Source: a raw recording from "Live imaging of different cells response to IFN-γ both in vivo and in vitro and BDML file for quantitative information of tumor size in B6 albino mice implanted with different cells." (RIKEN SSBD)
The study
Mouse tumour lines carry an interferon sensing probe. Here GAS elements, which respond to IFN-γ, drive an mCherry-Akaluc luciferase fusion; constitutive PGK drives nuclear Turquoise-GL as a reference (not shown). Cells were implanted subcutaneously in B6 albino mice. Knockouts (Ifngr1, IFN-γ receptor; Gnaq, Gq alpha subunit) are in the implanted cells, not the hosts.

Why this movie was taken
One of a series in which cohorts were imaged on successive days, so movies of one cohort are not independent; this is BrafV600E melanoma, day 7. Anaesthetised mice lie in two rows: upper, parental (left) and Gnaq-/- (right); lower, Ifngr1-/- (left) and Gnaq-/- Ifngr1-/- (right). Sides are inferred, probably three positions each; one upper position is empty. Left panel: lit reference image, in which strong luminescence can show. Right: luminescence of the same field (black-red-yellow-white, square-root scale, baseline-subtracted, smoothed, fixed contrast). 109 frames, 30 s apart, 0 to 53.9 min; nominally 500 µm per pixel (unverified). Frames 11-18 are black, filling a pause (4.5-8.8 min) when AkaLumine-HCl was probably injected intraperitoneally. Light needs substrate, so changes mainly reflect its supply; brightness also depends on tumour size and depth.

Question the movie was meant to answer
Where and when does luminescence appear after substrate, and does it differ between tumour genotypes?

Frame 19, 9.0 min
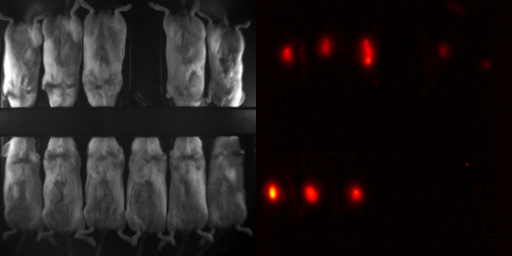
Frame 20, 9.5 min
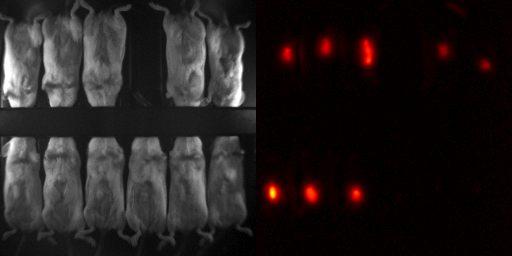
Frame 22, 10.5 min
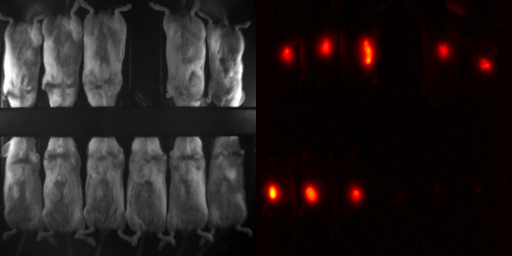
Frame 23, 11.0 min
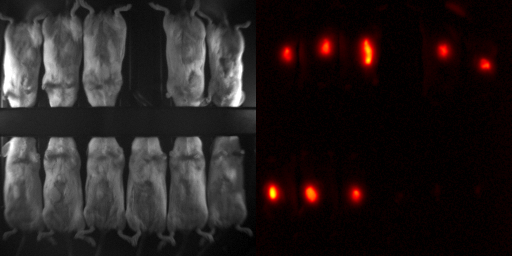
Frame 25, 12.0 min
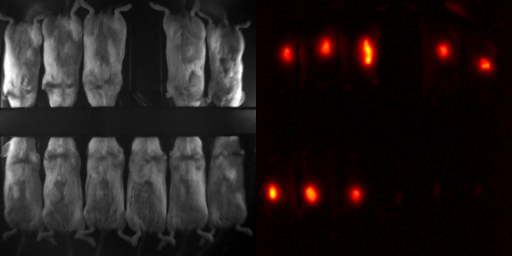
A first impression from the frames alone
Strong GAS-reporter light from tumours that should not sense IFN-γ. Frames: all three foci are bright at the first view after substrate, and one is then the brightest tumour of all. Their maxima overlap the parental range (summary). Established: type I interferon can form STAT1 homodimers that bind GAS, and reporters can leak. Inference: much of the light in this cohort may not report IFN-γ at all, or the knockout pool may contain unedited cells. This bears directly on what the probe measures.

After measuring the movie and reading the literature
Tumours lacking the interferon-γ receptor still glow
Melanomas whose cells lack the interferon-gamma receptor still gave off clear reporter light, on average about half that of normal tumours on day 7 in this cohort but much less in a second cohort, and the group's own paper already reports that the difference was not statistically significant.

What cannot be tested comes first: the movie has no reference channel, tumour volumes or interferon blockade, so why receptor-less tumours glow stays inferred.

What is seen is clear. Three of three presumed Ifngr1-/- melanomas reached integrated maxima of 39.7, 46.8 and 16.9, against 38.4, 65.8 and 120.4 for parental tumours and 0.1-0.3 for double knockouts in the same row. The light appears only after substrate and is unsaturated. Two of three reach the dimmest parental tumour, and the mean is 0.46 of parental, not significant with three mice a side.

The wording of the finding is stronger than the data. The focus that opens as brightest of all keeps that rank only in frames 19 and 20, and the two groups' traces overlap in 34 of 91 lit frames, never after frame 52. Receptor-less tumours peak and fade sooner, so early ranking and part of the overlap reflect substrate delivery. Taking each tumour's maximum, as the authors did, favours overlap.

Across six movies of two cohorts, lit foci always recur, but 12 of 18 focus-sessions reach the parental range: 9 of 9 on days 3 and 9, 3 of 6 on day 7, and 0 of 3 on May day 5. The day-7 ratio in May is only 0.15. From day 3 (0.91 in both cohorts) to day 7 the ratio falls; a post hoc stratified permutation test gives two-sided p about 0.005, though neither cohort alone is significant. The day-9 session, presumably after interferon-γ, looks reversed only because of one very bright tumour; its median ratio is 0.77.

The likeliest reading is ordinary: some reporter output does not need the receptor, through leak or other cytokines, and bulk light scales it by living cells. Day-3 similarity and the later fall fit this, but so would unequal growth. Nearly dark double knockouts speak against a simple fixed leak, unless that line has fewer or silenced cells; the paper reports lower reference fluorescence there, yet a low ratio too. A partly edited pool is contradicted by single-cell cloning and sequencing. Type I interferon is untested.

The source paper already says that parental bioluminescence exceeded Ifngr1-/- without statistical significance, that volume confounds it, and that other cytokines may act. Its Fig. 4A, by caption, plots days 3 to 7; I could not see it. What remains here is the time dependence of the comparison within a session, a caution for readers of single frames, not a new finding.

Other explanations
1. Other cytokines, rather than leak, as the main source: about 30%, inside the main explanation. For: the paper's own supposition. Type I IFN forming STAT1 homodimers is established knowledge; the review opened presents STAT1/2-IRF9 on ISRE as the main type I route. Against: the paper ascribes type I IFN sensitivity to ISP-ISRE, not ISP-GAS (B16F10). Untested.

2. Unedited or mixed pool: about 5%. Against: single-cell cloning and nucleotide sequencing. The functional IFN-γ test in Fig. 1D (caption only) is on B16F10; none was found in the text for the BrafV600E knockout.

3. Swapped positions or labels: about 7%. For: sides are inferred. Against: the lower row splits into three brighter and three dimmer foci in 4 of 5 four-genotype movies (May d7 has one exception), and the paper's flow cytometry order agrees.

4. Different cell number, growth or depth without any difference in reporter activity: cannot be excluded for the size of the ratio, since volumes are not in the movie; it still needs receptor-independent output for Ifngr1-/- to glow.

5. Substrate timing: rejected as the source of light, but accounts for the frame-19 ranking and much of the overlap of traces.

6. Camera, spill-over or autofluorescence: under 1%; double knockouts in the same row are about 170-190 times dimmer.

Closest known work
PMC10511040 (opened; source paper) is nearest: same cells, probe and measurement; reports the non-significant parental against Ifngr1-/- difference and proposes other cytokines. Left over here: only the within-session drift of the ratio, the post hoc day-3-to-day-7 fall (probably visible in its Fig. 4A), and an inconclusive day-9 session. None is a new finding.
PMC5266721 (opened, passages): review; STAT1 homodimer on GAS, type I IFN mainly STAT1/STAT2/IRF9 on ISRE.
PMC6452029 (opened, passages): IFN-γ reporter mouse with baseline signal in lymphoid organs and lung; not receptor-deficient tumours.
PMC11171215 (opened, passages): GAS-Luc2 lines in culture; passages read contain no receptor knockout.
PMC7305033, PMC7115926: tried, not in the open collection.

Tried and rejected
- Projection, averaging or excerpting: foci were measured in every frame, not in a projection. The archive's baseline subtraction, light smoothing and fixed contrast cannot make the foci; extra 3-px blur keeps the two brighter Ifngr1-/- foci (0.316, 0.306) above the dimmest parental (0.279). Taking each trace's maximum does help the overlap, because maxima fall at different times (34 of 91 frames overlap simultaneously). Group means hide single-tumour dominance on July d9 (166.7 Ifngr1-/-) and May d7 (156.5 parental).
- Saturation and light before substrate: rejected.
- Frame-19 ranking as higher expression: rejected.
- My earlier claim of a day-9 "reversal": withdrawn, one tumour carries it.
- My earlier 17-fold absolute brightening from the noise floor: withdrawn as evidence; the noise is coarsely quantised and the yardstick unvalidated.
- Unedited pool: contradicted by Methods.
- Day-9 lit-panel glow over Ifngr1-/- tumours: absent at frame 5, present at frame 30, so luminescence.
- Searches for other receptor-independent GAS tumour reports found nothing closer.

